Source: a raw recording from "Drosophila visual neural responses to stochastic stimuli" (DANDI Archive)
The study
The authors alter ion channel expression in single cell types of the fly's motion-detection circuit and ask how the timing of their signals affects the speed tuning of the direction-selective T4 (light-edge) and T5 (dark-edge) neurons.

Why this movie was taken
It is one of many recordings comparing manipulated flies with controls, not chosen for what it shows. Going by its label (T4T5_GC6f_Slo), this female is a genetic control: slo (slowpoke potassium channel) overexpression transgene with no target cell type. T4 and T5 in the optic lobe of the living fly carry GCaMP6f, brighter when calcium rises; two-photon, 930 nm. Left: fluorescence, fixed contrast. Right: dF/F against each pixel's 25th percentile, -59.9% (black) to +644.1% (white), so grey is not zero signal. 195 frames, each averaging 4 raw frames (about 0.31 s), 0 to 59.69 s at the stated 13 Hz (a header says 3 Hz, taken as an error); first 780 of 12762 raw frames. Lightly smoothed, enlarged 2x. Stimuli during the clip, their times, scale and orientation are not recorded. Stored frames appear motion-corrected; 90 raw frames were shifted back, so black margins and jumps are artefacts. Stripes or uniform flicker are probably stray stimulus light.

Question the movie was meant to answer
When, where and how strongly does calcium change in T4 and T5 neurons of a control fly during a visual-stimulus session?

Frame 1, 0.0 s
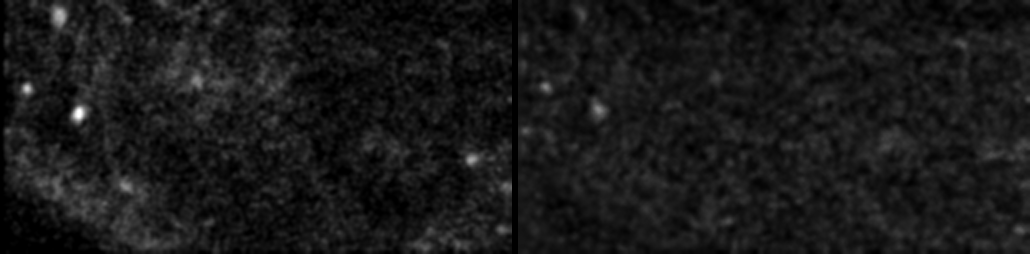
T4 and T5 neurons are the first strongly direction-selective cells in the fly's motion pathway. From other work, T4 dendrites in the medulla compare inputs about brightening at neighbouring points of the eye, and T5 dendrites in the lobula do the same for darkening. Inputs with different delays make each cell prefer one direction and a range of speeds. Four subtypes of each, one per cardinal direction, send axons to four lobula plate layers. The study changes input timing through ion channels. Slowpoke, a calcium-activated potassium channel, helps repolarise neurons, but here its transgene has no target cell type, so signalling should be near normal, a reference for manipulated flies.

At the start most of the labelled population is quiet. GCaMP6f is dim through most of the neuropil, with a faint diffuse band along one tissue edge, and dF/F is nearly flat, including in the close-up, where one small spot is barely raised. A few compact profiles, probably axon terminals or neurites, shine much brighter; two neighbours are modestly above their own baseline, suggesting slightly raised calcium, while others stand out less in dF/F and may simply hold more indicator or steadily higher calcium. The layers cannot be assigned from this frame, and nothing yet shows a stimulus response.

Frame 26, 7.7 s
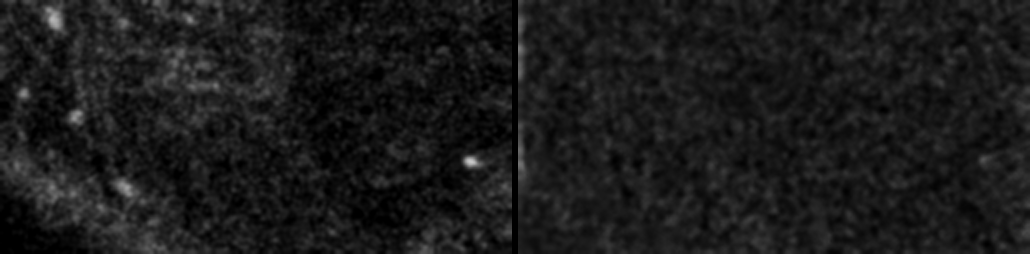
T4 and T5 stay mostly near resting calcium, but two local groups become weakly active in turn. A patch at the upper border of the labelled neuropil rises within 0.3 s, peaks near 0.6 s and is almost back to baseline by 2.5 s. The separate neuropil region rises more slowly, peaks near 1.2 s, fades from about 2.5 s and is gone by 3.7 s. It brightens again in the same place near 5 s, together with faint fine neurites beside the compact profiles, and is lost again by 6.5 s. That return to one site suggests a local group of dendrites or terminals briefly receiving enough excitation to admit calcium, perhaps from motion crossing their part of the visual field. Spontaneous input or a small shift in focal depth could also explain it, and stimulus times are unknown.

The brighter of the two neighbouring profiles dims steadily and loses its dF/F by 7.7 s, consistent with calcium settling toward baseline or with it leaving focus. The compact profile on the opposite side stays bright with little dF/F, which fits high indicator content or steady calcium rather than a response.

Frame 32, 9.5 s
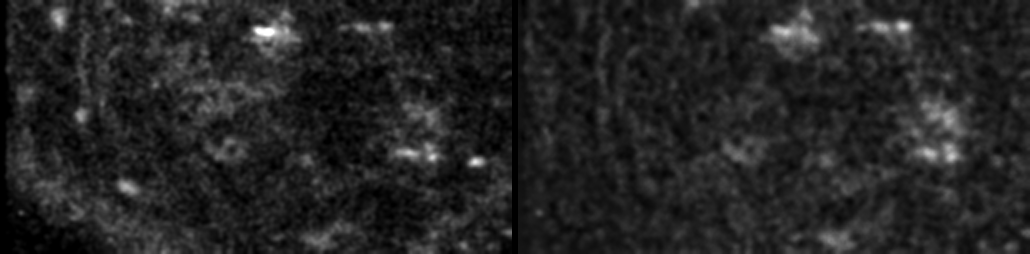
Groups of T4 and T5 neurites now become active in sequence, the first strong, widespread activity in the clip. A curved process and a patch at the upper tissue margin brighten by 8.0 s. The curved process fades within about half a second, while activity appears by 8.6 to 8.9 s in a straight, thin process, the small patch next to it and the lower neuropil. From there it climbs: a mid-neuropil patch leads at 9.2 s and patches along the upper margin reach several times baseline by 9.5 s. A separate neuropil region rises from 8.9 s and is strong by 9.5 s.

Because the visual map is preserved in these layers, the climb from lower to upper neuropil after 8.6 s would fit a moving edge crossing successive receptive fields, each opening calcium channels as excitation arrives. The earlier activity at the upper margin does not fit that single pass, so another direction or subtype may have driven it; stimulus timing is unknown. The thin processes are probably axons or connecting neurites carrying that depolarisation. The steady compact profiles stay visible, so lateral movement cannot explain the new patches, although a slight focus change could contribute to the faint lines.

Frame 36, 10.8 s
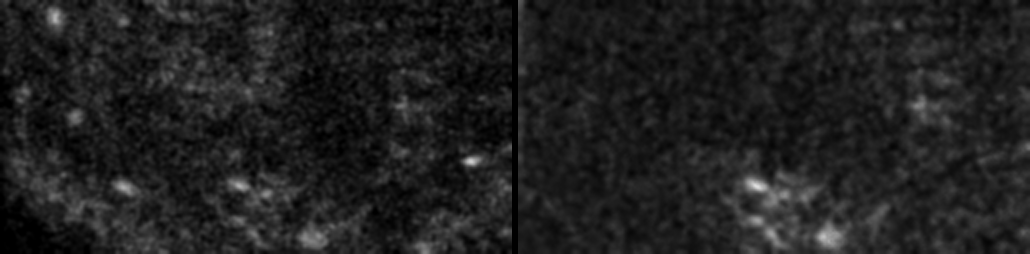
Activity now passes from one T4/T5 group to another. The upper-margin patches lose calcium from 9.8 s and are nearly back to baseline by 10.8 s. The separate neuropil region peaks near 9.8 s and declines more slowly. Its lower, bar-shaped part drops sharply between 10.2 and 10.5 s, while the part above is still weakly active at 10.8 s. That unevenness suggests separate neurites losing their excitation at different moments; the decays of about a second probably combine calcium removal with GCaMP6f's own slow fall.

The lower neuropil, active at 9.5 s but quiet at 9.8 to 10.2 s, reactivates at its margin by 10.5 s. By 10.8 s a cluster of compact profiles just above it has jumped from baseline to several times that level within one averaged frame. Such fast, local recruitment would fit motion reaching a new part of the visual map or favouring another subtype. The steady profiles persist, so sideways drift is an unlikely cause, though a focus change remains possible.

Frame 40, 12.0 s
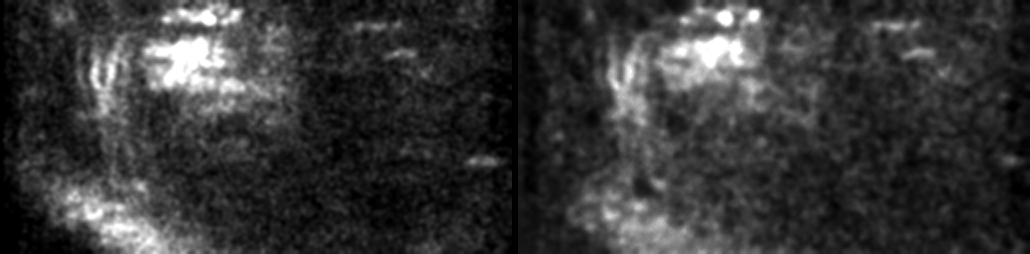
Activity sweeps through T4 and T5 from the lower neuropil toward the upper tissue margin, in the strongest response so far. A cluster of compact neurites or terminals is active in the lower neuropil at 11.1 s, has a second focus further up at 11.4 s, becomes a large, intense patch in the upper neuropil by 11.7 s and extends to the margin by 12.0 s, while lower groups fall back. Long, thin neurites beside it, probably axons, light up alongside, and the diffuse edge band brightens from 11.7 s. The separate neuropil region advances in the same direction.

These neuropils are retinotopic (PMC5582866), so a moving edge crossing neighbouring receptive fields, each admitting calcium in turn, is the likeliest cause, though stimulus times are unknown. The sweep continues the recruitment that began at the lower margin at 10.5 s.

The steady profile and the one beside the edge band stay in place through 11.7 s, so bulk movement cannot carry the activity upward; the black areas only hide tissue. At 12.0 s a sideways shift smears the steady profile and probably makes the parallel copies of the thin neurites, so amplitudes there are less certain.

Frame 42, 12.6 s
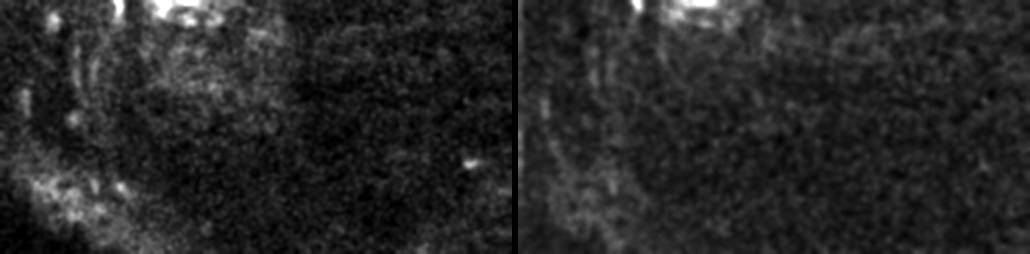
The sweep through T4 and T5 reaches the upper tissue margin and begins to end, as groups it has passed lose calcium. The intense cluster now lies at the margin, partly out of view, because the newest active groups are there; the neuropil beneath, brightest at 11.7 s, falls by more than half its rise between 12.0 and 12.3 s and again by 12.6 s. At 12.3 s the thin neurites resolve into a single sharp pair, which supports the reading that the parallel copies at 12.0 s were a sideways blur, and they then dim. The diffuse edge band peaks only at 12.3 s, so whatever it contains is excited late in the sweep.

This order, each region rising and then falling after the one below it, fits an edge leaving one set of receptive fields after another. The drop by about half in each averaged frame matches clearance seen through GCaMP6f, whose dendritic signal in hippocampal neurons halves in roughly 0.3 s (PMC5138832). The steady profile is crisp and barely moves, so a change of depth is not needed, though a small one cannot be excluded.

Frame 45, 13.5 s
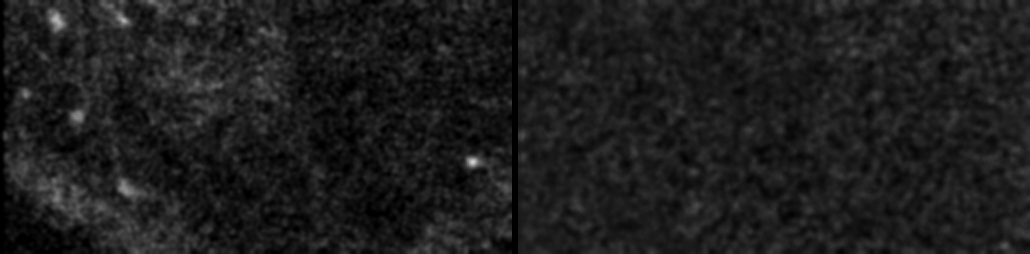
The T4 and T5 population returns to rest. By 13.5 s dF/F is flat almost everywhere, and the remaining GCaMP6f signal, in the diffuse edge band and a few compact profiles, is mostly resting fluorescence.

The upper cluster loses more than half of its rise between 12.6 and 12.9 s and about half of the remainder in the next 0.3 s; the neurite pair disappears over the same period. The neighbouring bright stub at the margin lasts until 12.9 s and is weak by 13.2 s. A fall by half roughly every 0.3 s is what GCaMP6f allows once excitation stops and pumps and buffers clear calcium (PMC5138832), so the edge or other stimulus has probably passed beyond the receptive fields in view. The steady profile opposite stays bright and in place, which argues against a general loss of signal or tissue leaving the field.

One small neuropil patch on the steady profile's side, near the upper margin, rises weakly at 12.9 s and is gone by 13.5 s. It may be the last group reached by the sweep in the separate neuropil, or residual movement.

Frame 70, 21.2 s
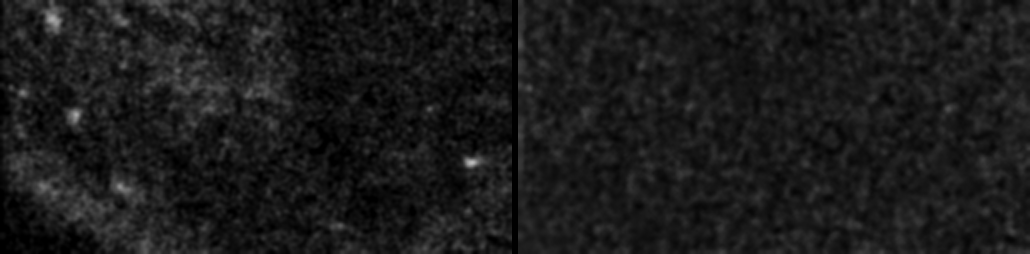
The T4 and T5 neurons stay near resting calcium for nearly eight seconds, with dF/F flat across the neuropil and the active groups seen around 9 to 12 s not reappearing. T4 and T5 are known from other work to respond little without motion in their preferred direction, so they may be receiving no effective motion now, but stimulus times are unknown.

The compact profiles hold their brightness and arrangement with almost no dF/F, again fitting high indicator content or steady calcium. The isolated one opposite looks stretched at 17.2 s, with a faint dF/F rise beside it that is essentially gone by 20.0 s. A small sideways shift explains this as well as a weak calcium rise does.

The upper cluster's complete silence, with the tissue in the same place as during the sweep, shows that its brightness near 12 s was a transient response and that these cells have little spontaneous calcium activity.

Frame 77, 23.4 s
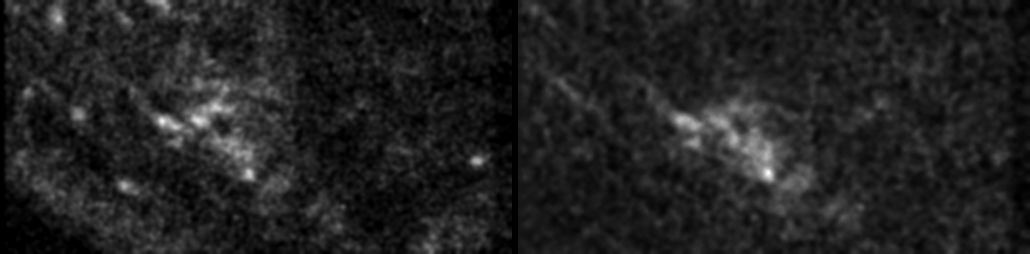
T4 and T5 neurites become strongly active again after the long quiet, and calcium appears in successive groups across the neuropil. One process at the upper tissue margin rises first, by 21.8 to 22.2 s. At 22.5 s a short neurite beside a compact profile lights up along with spots at the lower tissue margin, and by 22.8 s branched processes in the lower neuropil reach several times baseline. These dim at 23.1 s as patches just above them brighten, and by 23.4 s the strongest activity lies further up, in a mottled, oblique cluster of probable dendrites or terminals.

Thin neurites leading toward the cluster light up too, probably axons or connecting fibres sharing the depolarisation. This climb from lower to upper neuropil fits motion crossing neighbouring receptive fields, although subtype differences or spontaneous input remain possible. It follows the same direction as the sweep at 10.8 to 12.3 s but through partly different, more obliquely arranged groups, so the motion may differ somewhat in direction.

The compact profiles hold their places from 21.8 to 23.4 s, so sideways drift cannot explain the progression; a changing focal depth still could.

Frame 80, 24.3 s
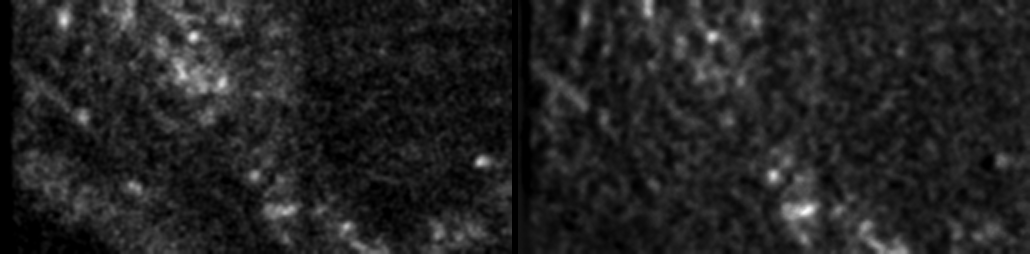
Activity in T4 and T5 moves on from the mottled cluster to the upper neuropil while a lower group becomes active again. At 23.7 s the cluster gives way to two bright bands of neurites or terminals, one holding a compact spot with very high dF/F. A short bar in the lower neuropil, already lit at 22.8 s and dim at 23.4 s, brightens again. By 24.0 s the spot has faded and GCaMP6f is brightest in the upper patch, which drops sharply by 24.3 s to little dF/F. The bar stays active, now with neighbouring fragments.

The upper patch fits the continued climb of a moving edge, but the bar's return does not. Fresh motion in that part of the visual field, or a subtype preferring another direction, fits better, though stimulus timing is unknown.

The compact profiles jump sideways together at 23.7 s, by nearly twice their own width, return near their places at 24.0 s and shift part of the way again at 24.3 s. The bands' shape and dF/F are therefore unreliable, but a sideways jump does not explain activity moving upward, and the bar keeps its shape through it.

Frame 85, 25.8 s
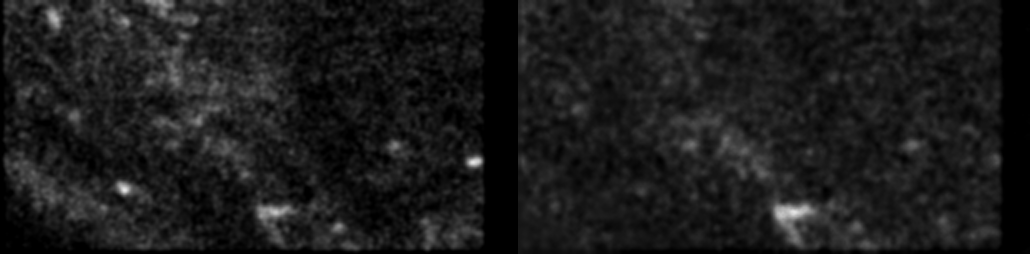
Activity in T4 and T5 contracts to one persistent site while the other recruited groups return toward rest. The bar in the lower neuropil, bright since 23.7 s, stays strongly raised through 25.8 s, with a short branch running from it. Roughly two seconds of elevation suggests that these neurites or terminals still receive excitation and admit calcium, because GCaMP6f would probably have faded noticeably after a single brief input. Continued motion in their preferred direction could do this, but stimulus times are unknown.

The upper patch loses its remaining bright spots by 24.6 s and stays diffuse, and the thin neurite near the compact profiles fades too. Fragments beside the bar last until about 25.2 s, then weaken; a separate short neurite further along appears at 25.2 s and is gone by 25.8 s. A weak diagonal band above the bar comes and goes, so spreading activity is uncertain.

The steady profile doubles at 24.6 s, so movement blurs the early losses, but the bar's persistence through these shifts supports real sustained calcium.

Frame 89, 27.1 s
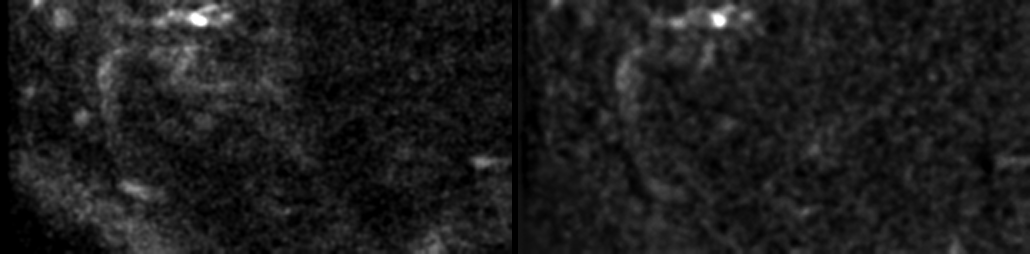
The lower-neuropil bar of T4/T5 neurites finally loses its excitation. It stays strong at 26.2 s, falls step by step through 26.5 and 26.8 s, and is almost at baseline by 27.1 s. Most landmarks hold their places until 26.8 s, so this decline over under a second fits calcium clearance plus GCaMP6f's own decay. The diagonal band above fades over the same period, so it was probably real weak activity, which the 25.8 s note left uncertain.

Other groups switch on. A process with a swollen tip, perhaps an axon and terminal, flashes at the upper margin at 26.2 s and dims by 26.5 s. A small upper patch and a faint curved process rise at 26.8 s. By 27.1 s the curved process is stronger and a marginal cluster is several times its baseline. This could be motion reaching other receptive fields, with stimulus times unknown. The tissue also shifts at 27.1 s, smearing the steady profile, so the cluster may partly have moved into view; the curved process's earlier appearance favours genuine calcium entry there.

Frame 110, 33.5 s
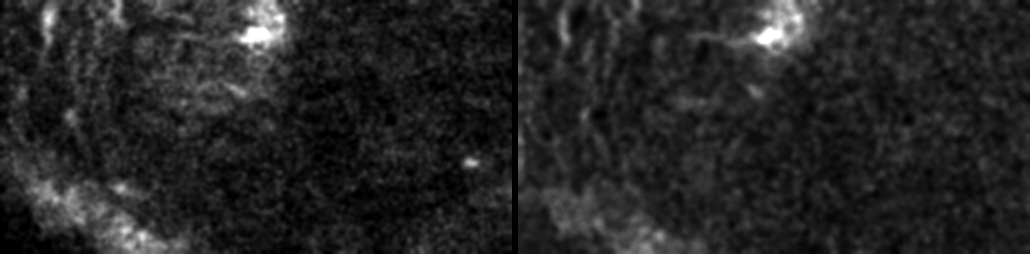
T4 and T5 neurites finish one bout, rest, then begin another at the upper tissue margin. The curved process peaks at 27.4 s with the marginal cluster, then hands over to thin neurites, the diffuse edge band and a faint mid-neuropil patch by 28.0 s. By 28.9 s only one thin neurite beside the compact profiles is clearly raised, and dF/F is nearly flat from 29.2 to 30.2 s, as expected once excitation ends and calcium is cleared. Weak activity returns in a forked pair of fine neurites at 31.4 s, then in a small branched process of the separate neuropil from 32.0 to 32.6 s, which is quiet by 33.5 s.

At 33.2 s short neurites and a compact patch flash at the upper margin. By 33.5 s the patch has become a mottled cluster at several times baseline that reaches further inward, and fine neurites and the edge band rise too. This start at one edge of the neuropil fits a moving edge entering the receptive fields there better than wide-field motion, which should excite all positions together, though stimulus times are unknown. The compact profiles shift only slightly from 32.6 s, so sideways drift is unlikely.

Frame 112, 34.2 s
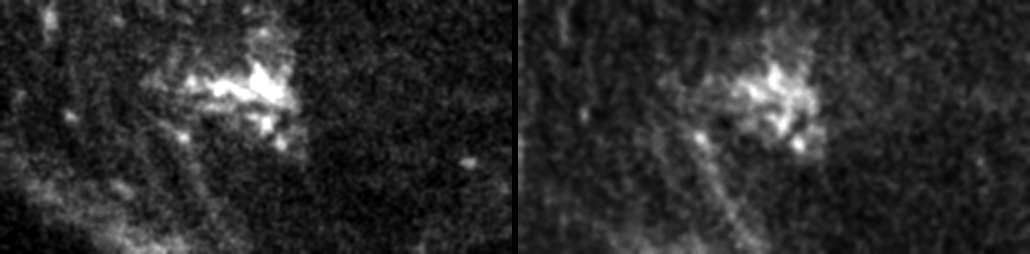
Activity in T4 and T5 now sweeps inward through the neuropil as neighbouring groups are recruited in turn. The upper cluster's active zone extends inward from the tissue margin at 33.8 s, while a spot near its original site remains raised. By 34.2 s that site is weak, and GCaMP6f is strongest deeper still, in a broader patch reaching toward the compact profiles, with bright fragments beyond it. An oblique fibre with a bright tip, perhaps an axon or connecting neurite, lights up below.

A moving edge crossing successive receptive fields would explain this rise ahead and fall behind. The direction is opposite to the sweeps at 10.8 to 12.3 s and 22.8 to 24.0 s, so the motion has probably reversed, with different direction subtypes responding, though stimulus times are unknown. The compact profiles shift together by only a few pixels, far less than the activity travels, so drift cannot produce the sweep. The diffuse edge band and fine neurites dim by 34.2 s, consistent with fading excitation, although a depth change could contribute.

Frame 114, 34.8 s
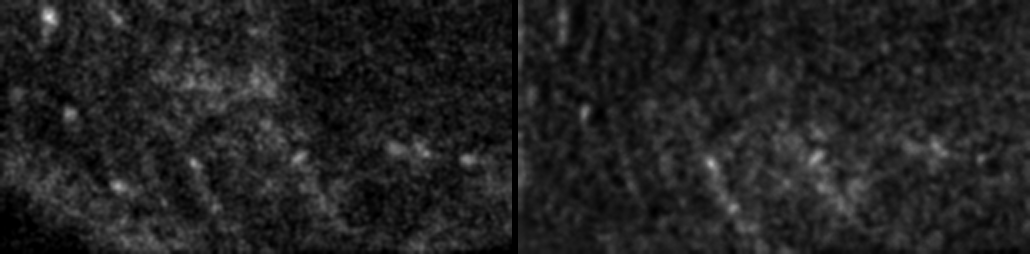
The sweep through T4 and T5 is ending, with the neurites recruited first falling silent before those further inward. At 34.5 s the broad patch has lost most of its GCaMP6f signal, while the fragments at its inner end remain several times baseline. By 34.8 s both are close to rest, leaving a short neurite just below the fragments and a faint branch running from it.

This order supports the moving-edge reading at 34.2 s, with excitation leaving each receptive field in turn, though stimulus times are unknown. The oblique fibre peaks at 34.5 s, after the patch, then fades. It may be an axon whose calcium lags, or it may belong to cells excited later. Two small profiles near the steady one rise weakly at 34.8 s, perhaps a new local response.

The compact profiles largely hold their places and brightness. The patch's near-total loss in 0.6 s spans about two GCaMP6f half-decays (PMC5138832), so calcium clearance explains most of it, although a small depth change may add.

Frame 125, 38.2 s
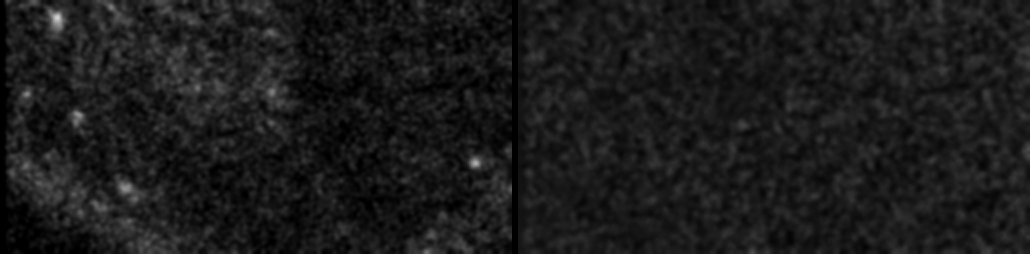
T4 and T5 finish this bout and return to rest, so calcium in the population again comes in bursts separated by seconds of quiet. The short neurite, its branch and the oblique fibre are all near baseline by 35.4 s. The two small profiles beside the steady one are also gone, so any local response there was very brief. One last small spot is raised at the lower tissue margin at 35.1 to 35.4 s and silent by 36.0 s. The lower margin is also where the upward sweep began at 10.5 s, so the inward sweep seems to leave the field through the groups at which the earlier one entered. dF/F then stays flat to 38.2 s.

Excitation has probably ended, letting pumps and buffers clear calcium. An absence of preferred-direction motion would explain the silence, though stimulus times are unknown. The steady profiles and diffuse edge band remain visible, so the signal has not been lost generally. The compact profiles shift together by only a few pixels between 34.8 and 35.4 s, too little to account for the end of the sweep.

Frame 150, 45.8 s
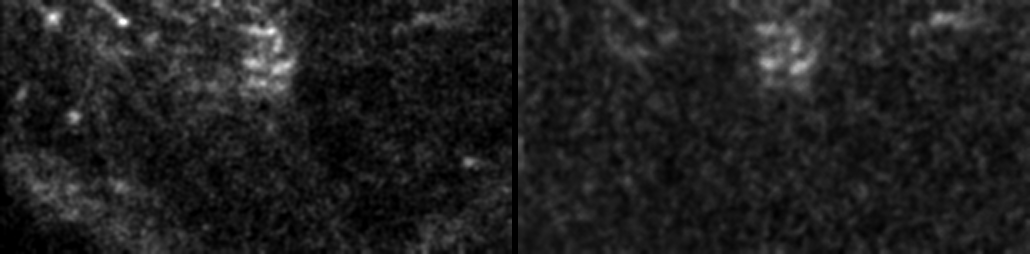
T4 and T5 stay at rest for more than six further seconds, then activity enters again from the upper tissue margin. dF/F is nearly flat through 44.9 s; a faint rise beside the steady profile at 39.4 s fits a slight shift better than calcium entry. At 45.2 s a process with a swollen tip, perhaps an axon and terminal, flashes at the upper margin; at 45.5 s it is still bright and small spots next to it join. By 45.8 s it has weakened, and a cluster of short, stacked bands, probably dendrites or terminals, reaches several times baseline at the border of the dimly labelled neuropil. A patch further along the upper margin rises too.

The start at the margin recalls the onset at 33.2 s, so motion may be entering the same part of the visual map. The major bursts began near 8, 22, 33 and now 45 s. Other control flies recorded the same way have bursts near the same times, so a stimulus sequence probably drives them, though its timing is not recorded here. The compact profiles shift together only slightly, too little to create the cluster.

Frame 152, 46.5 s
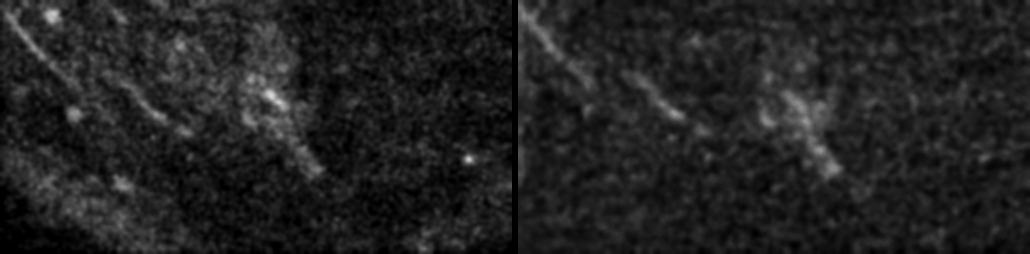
Activity spreads inward through T4 and T5, with each group bright for only a fraction of a second. By 46.2 s the stacked-band cluster has extended away from the tissue margin and its inner part has the strongest GCaMP6f signal, while the patch further along the margin has gone silent. By 46.5 s most of the cluster is much weaker, and calcium is highest in an oblique process reaching deeper.

The inward order resembles the 34.2 s sweep and uses partly the same groups, so a moving edge crossing neighbouring receptive fields in a similar direction is plausible, with stimulus times unknown. A thin neurite beside the cluster lights up at 46.2 s and a second, roughly parallel one near the compact profiles at 46.5 s; both are probably axons or connecting fibres of different cells, excited in turn.

The compact profiles stay almost in place, so sideways drift cannot explain the spread. The cluster loses about half of its rise in 0.3 s, which GCaMP6f can follow (PMC5138832), so calcium clearance alone is enough, although one profile's smear at 46.2 s shows some brief movement.

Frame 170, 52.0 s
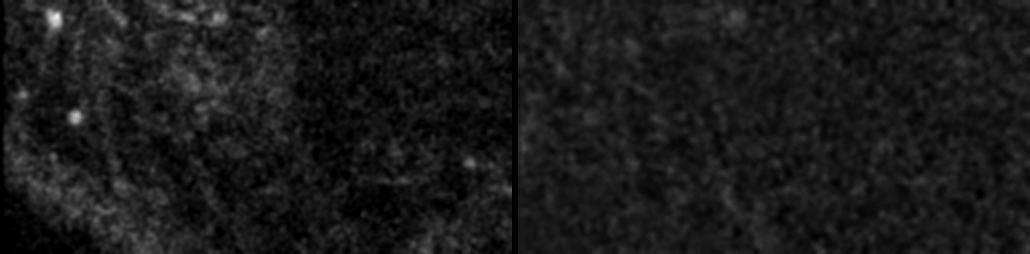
The inward sweep runs on to the lower tissue margin, and several separate T4/T5 groups are then active before the population rests at 52.0 s. At 46.8 s beads appear further along the oblique process, and at 47.1 s the brightest spots lie at the lower margin, where they fade from 47.4 s as the thin neurites also dim. A late spot in a similar place ended the previous bout, which supports a repeated sweep. The deep end of the oblique process is weakly active again at 48.3 s, so its cells may receive fresh input.

Activity then jumps to the dimly labelled neuropil: a small branched process lights up at 48.9 s and fades by 50.2 s, when a patch below it remains weakly raised. A single edge crossing the map does not explain this; other motion directions or another subtype could.

A curved process beside the compact profiles rises at 50.5 s, is stronger at 50.8 s and is followed by a neurite pair alongside at 51.1 s, probably axons whose dendrites and terminals lie out of plane. The profiles shift by only a few pixels, though a depth change remains possible.

